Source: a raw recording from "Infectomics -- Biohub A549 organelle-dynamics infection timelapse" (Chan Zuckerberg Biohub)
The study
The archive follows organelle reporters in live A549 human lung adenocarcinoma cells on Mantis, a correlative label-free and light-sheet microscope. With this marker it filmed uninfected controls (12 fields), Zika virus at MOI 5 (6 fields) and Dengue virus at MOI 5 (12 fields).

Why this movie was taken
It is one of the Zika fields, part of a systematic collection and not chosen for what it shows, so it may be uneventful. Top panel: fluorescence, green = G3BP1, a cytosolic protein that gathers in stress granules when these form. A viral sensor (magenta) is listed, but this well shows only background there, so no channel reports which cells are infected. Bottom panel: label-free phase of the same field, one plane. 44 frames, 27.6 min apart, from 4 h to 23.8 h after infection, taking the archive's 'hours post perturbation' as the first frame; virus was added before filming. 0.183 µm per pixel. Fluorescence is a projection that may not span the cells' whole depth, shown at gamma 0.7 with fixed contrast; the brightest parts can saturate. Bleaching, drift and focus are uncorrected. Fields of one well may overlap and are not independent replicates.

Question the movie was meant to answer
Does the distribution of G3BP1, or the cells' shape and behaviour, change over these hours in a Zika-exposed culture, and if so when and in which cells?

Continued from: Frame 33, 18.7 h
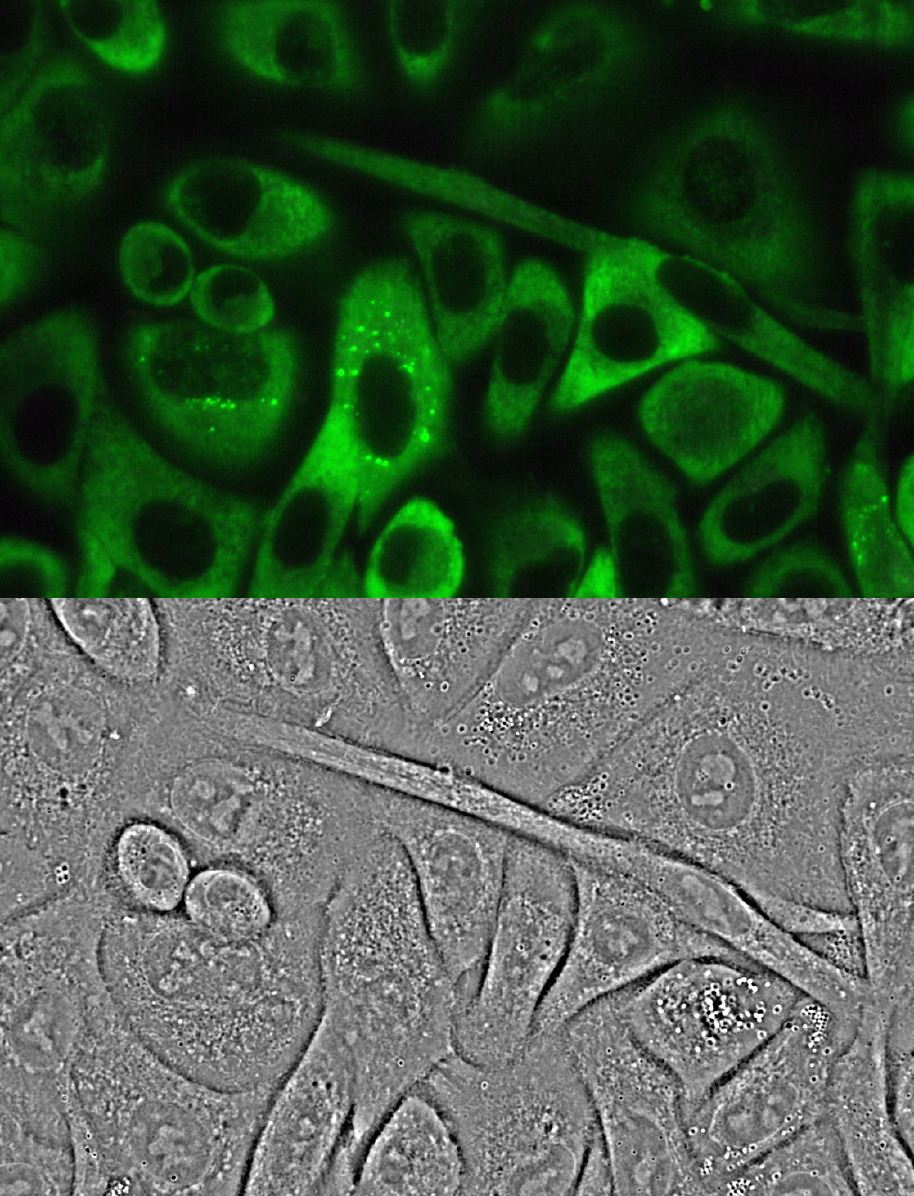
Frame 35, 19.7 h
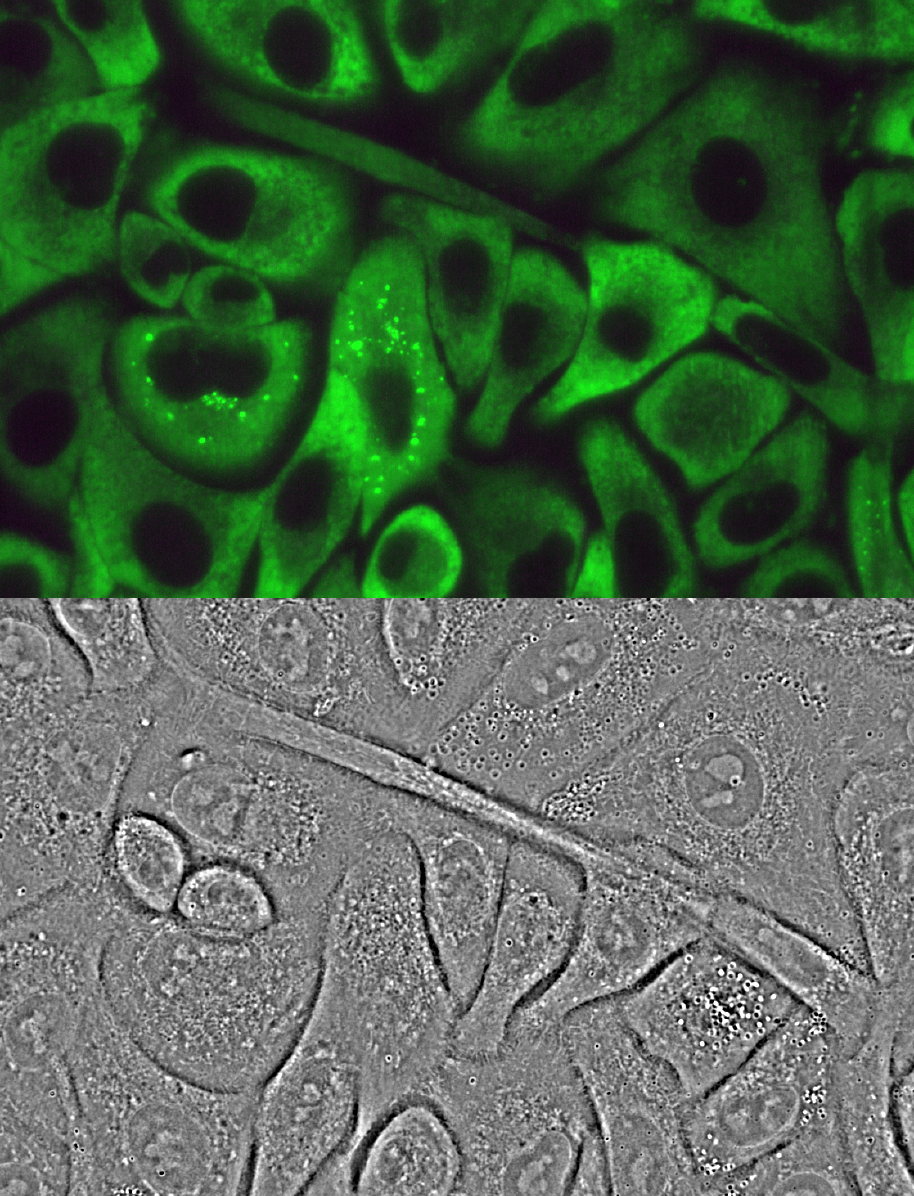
The stress response is holding, and the third cell now looks like a real, if weaker, responder: the cell at the lower right edge still shows fine G3BP1 puncta at 19.7 h. The bright lower cell keeps its scattered granules, now visible for about five hours. In the large flat cell, granules gather beside the concave face of a kidney-shaped nucleus. In other work, Zika replication compartments can indent nuclei this way, but that is only a possibility here. Thin cells brighten at 19.7 h, so the plane has probably moved down, and changing granule counts cannot be read as growth.

The long spindle-shaped cell withdraws its side branch by 19.2 h and moves its nucleus along its axis toward the opposite end from its long tail, consistent with continued migration. The branched cell's neighbour draws its lower end into a tail.

The fusiform cell's daughters look more angular but still have not respread. Bright round spots over the upper-right cell at 19.2 h do not persist there, so they are probably floating debris, not granules.

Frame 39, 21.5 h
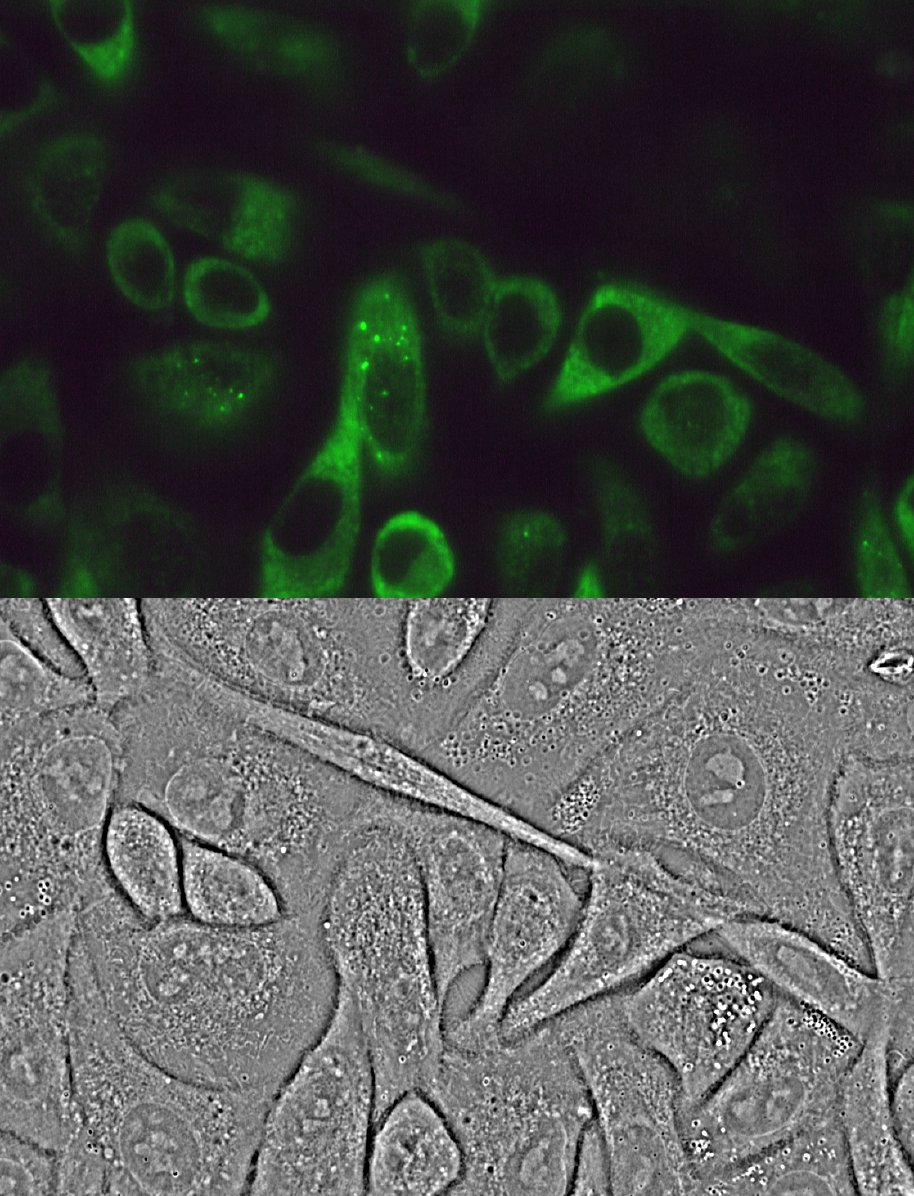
The stress response is reaching a fourth cell. The broad cell at the lower edge, beside the bright compact cell, is dim and diffuse through 20.6 h, then carries many fine G3BP1 puncta by 21.0 h; at least one bright spot remains at 21.5 h. This again fits condensation within one frame interval, as translation initiation stalls cell by cell. The third responder, at the lower right edge, also keeps its fine puncta, so its response is sustained.

The first two cells still hold abundant granules at 21.0 h. In the large flat cell they stay clustered at the nuclear indentation, perhaps because organelles or mRNA concentrate there. The fluorescence collapse at 21.5 h is probably an upward focal shift, since phase shows intact cells, so it does not mean granule or protein loss.

The branched cell stretches a tapered lower tail. The long spindle-shaped cell now has its nucleus beyond the branched cell; the narrow, nucleus-free lens on the other side is probably its trailing tail, still thick in phase, so the cell body has led and its rear has yet to follow. The fusiform cell's daughters grow pointed and angular yet remain compact more than five hours after dividing.

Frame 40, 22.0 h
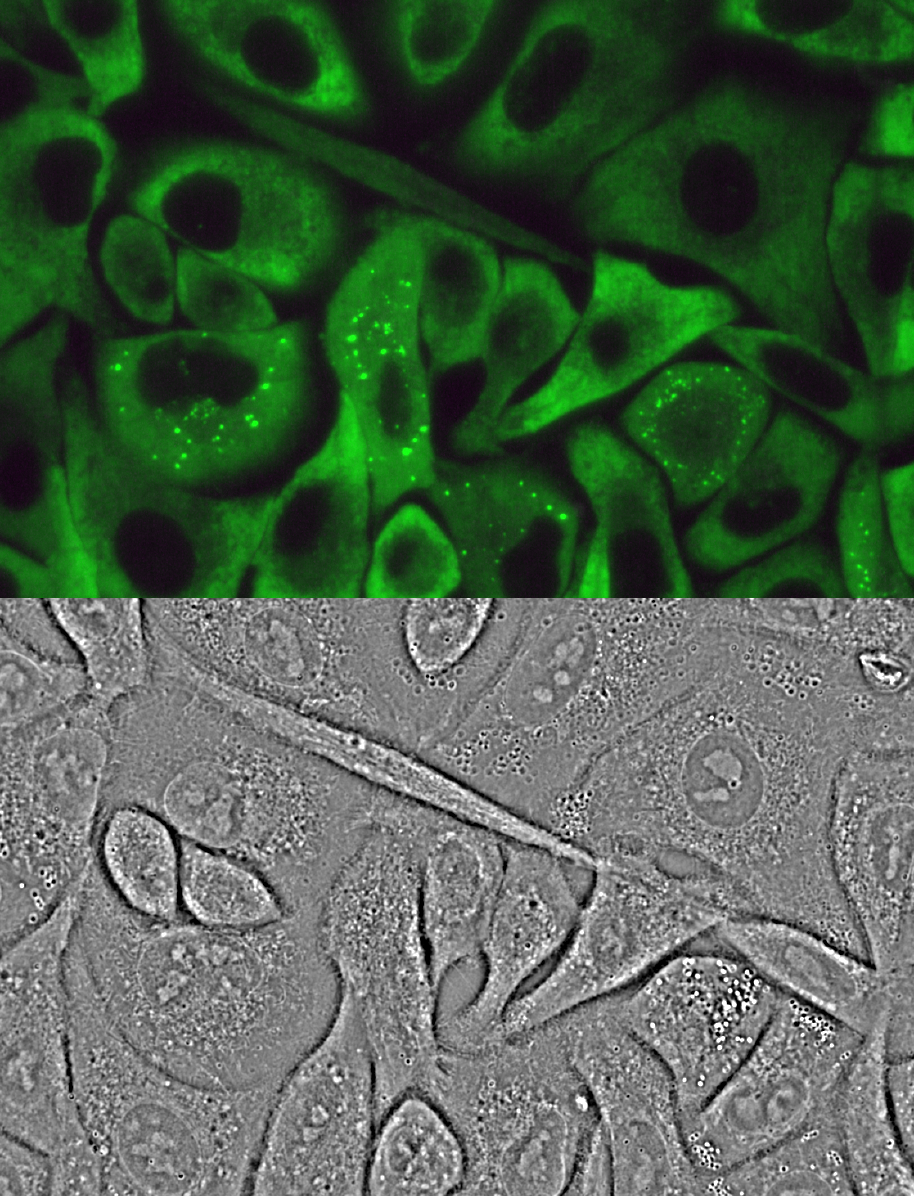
The stress response has reached a fifth cell, while the first three sustain theirs. The droplet-filled cell beside the spindle-shaped neighbour now carries many fine G3BP1 puncta around its nucleus, where none were distinct at 21.5 h. Droplets exclude G3BP1 and cluster to one side, so they do not readily explain these puncta. Condensation within one interval would match the earlier responders, but the poor plane at 21.5 h could have hidden an earlier start.

G3BP1 signal returns across the field, confirming that its collapse was focal. The fourth cell still has granules, some gathered beside its nucleus, but only about half as many as at 21.0 h in a comparably bright frame, so its response may already be waning or its granules merging. The large flat cell keeps a fine cluster in its nuclear indentation and larger granules farther out, perhaps through fusion or continued mRNA recruitment.

Diffuse cells still touch responders, supporting staggered, cell-intrinsic translational stress, possibly from viral RNA sensing. Shapes barely change, and the fusiform cell's daughters remain compact and granule-free.

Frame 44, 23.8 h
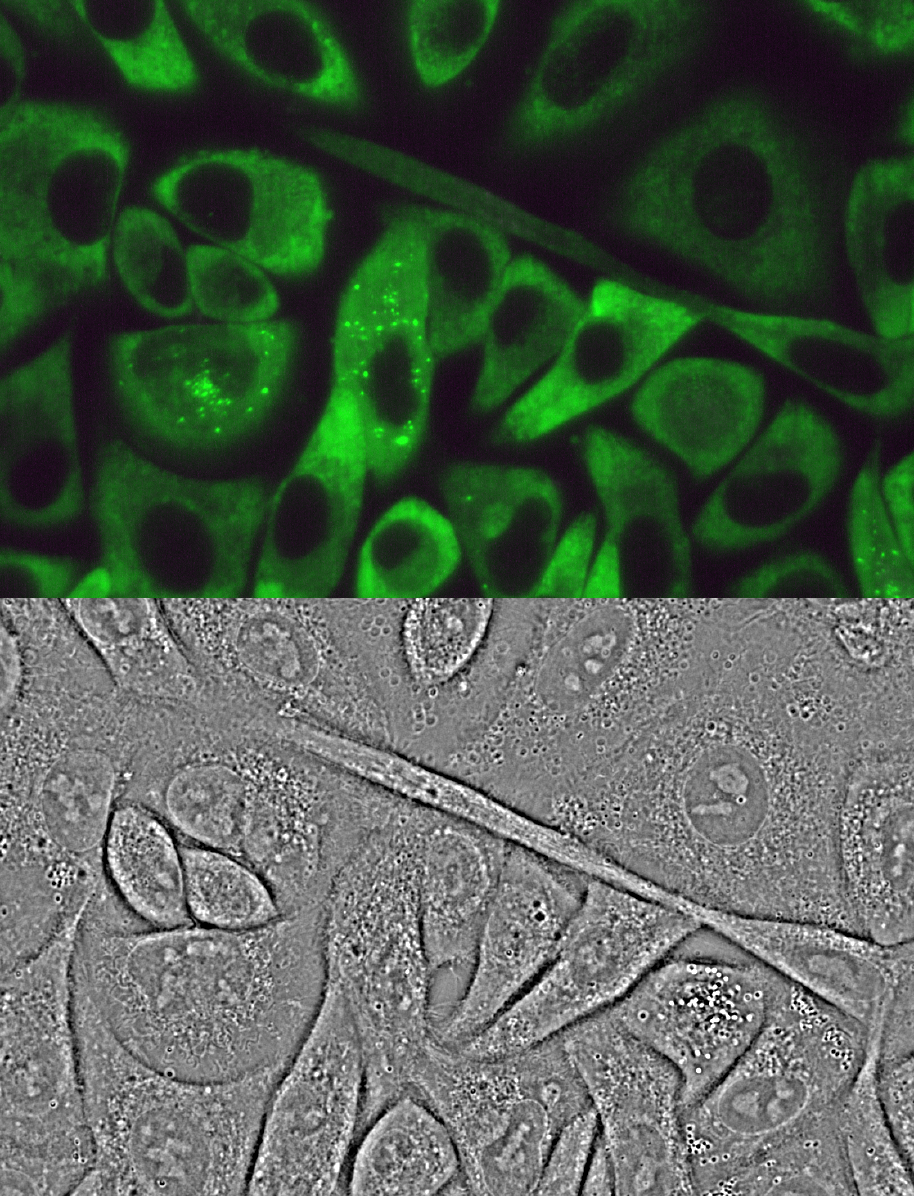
The stress response is now resolving in some cells while it persists in others. The droplet-filled fifth cell has fine G3BP1 puncta at 22.0 h that grow fewer and fainter; at 23.3 h about ten fine ones remain, mostly over its nucleus, and at 23.8 h none is distinct. The fourth cell falls from about a dozen granules to one or two faint spots. At 23.3 h thin cells are as well seen as at 22.0 h, and other cells still hold bright granules at 23.8 h, so focus alone does not explain the loss. Granules probably dissolved as translation initiation recovered, perhaps through GADD34-PP1 dephosphorylating eIF2α; viral suppression of granules is another possibility. In other work, hepatitis C virus makes granules cycle on and off in interferon-treated liver cells, with GADD34 opposing eIF2α phosphorylation [PMC4996823].

The first two responders keep abundant granules after about nine hours, with the large flat cell's concentrated at its nuclear indentation, and the third keeps fine puncta. None has rounded up or died. The spindle-shaped cell draws in the tip of its trailing tail, while a narrow strand past the branched cell still links the tail to its nucleus-bearing body. The fusiform cell's daughters stay compact.

G3BP1 therefore changed from 14.6 h in about five cells, although without infection labels in view, Zika cannot be named as the cause.

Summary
G3BP1 reports whether untranslated mRNA is condensing. It is soluble while translation initiation runs, and joins mRNA in stress granules when initiation stalls. From 4 to about 14 h, these A549 cells kept G3BP1 diffuse while they crawled, exchanged space and divided (5.4–5.8, 7.2–7.7, 10.9–11.4 and 13.2–13.7 h, and probably at 6.3–6.8 and 13.7–14.1 h in cells at the field's edge). G3BP1 entered the former nuclear region at mitosis and was excluded again as nuclei reformed.

At 14.6 h the bright lower cell filled with granules, and the large flat cell became distinctly granular by 15.1 h. A cell at the lower right edge followed by 18.7 h, the broad cell at the lower edge by 21.0 h and the droplet-filled cell by 22.0 h. The first two kept granules to 23.8 h and the third kept fine puncta. The fourth thinned from 22.0 h and the fifth lost its last distinct puncta between 23.3 and 23.8 h. Responders stayed spread beside diffuse neighbours, which fits translational stress arising cell by cell, probably through eIF2α phosphorylation.

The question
The movie answers partly. G3BP1 distribution does change, in about five cells, from 14.6 h: compare diffuse cytoplasm at 12.7 h with granules at 18.7 and 23.8 h. Most cells stay diffuse; a grainy patch beside a nucleus at the upper edge is present from about 20 h and never resolves into distinct granules. Two uninfected fields from another well show no sustained rise in G3BP1 spots over the same hours, whereas two other Zika fields of this well do, from about 14.6 h and about 19 h. The granules are therefore associated with Zika exposure, but the fields may overlap and only one control well was seen. Without an infection label, individual responders cannot be called infected: in calicivirus infection, uninfected bystanders also assemble G3BP1 granules [PMC8976915]. Shape and behaviour change throughout through migration, crowding and division, but no visible cell death or general rounding accompanies the granules here. Focus shifts, notably at 16.9 and 21.5 h, make granule counts unreliable.

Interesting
1. Granules last about nine hours in two cells but only about one and a half to three hours in two others. Cells may differ in viral RNA load or in GADD34 feedback. The difference is fairly secure, the cause speculative. A translation reporter filmed with G3BP1, with and without PKR or GADD34 knockdown, followed by staining for viral RNA, would test this.

2. The large flat cell's granules line one side of its nucleus at 18.7 h and cluster in an indentation there by 23.8 h. A replication compartment could do this, but so could a Golgi or centrosome region, and in Zika infection the centrosome and Golgi lie close to the viral compartment [PMC8699624]. Its nucleus was already notched on another side at 9.1 h, so my confidence is low. Staining for dsRNA, NS3, Golgi and centrosome, or electron microscopy, would separate these.

3. The fusiform cell's daughters remain compact almost eight hours after division, and the bright cell at the lower edge, probably also a daughter, for more than nine, although earlier daughters respread within about an hour. In an uninfected field a daughter born near 15.5 h likewise stays a compact oval, growing only from about 210 to 270 µm² by 23.8 h. Slow respreading therefore need not involve Zika; crowding or weak adhesion is likelier. Respreading times across all uninfected fields and focal-adhesion staining would test it.

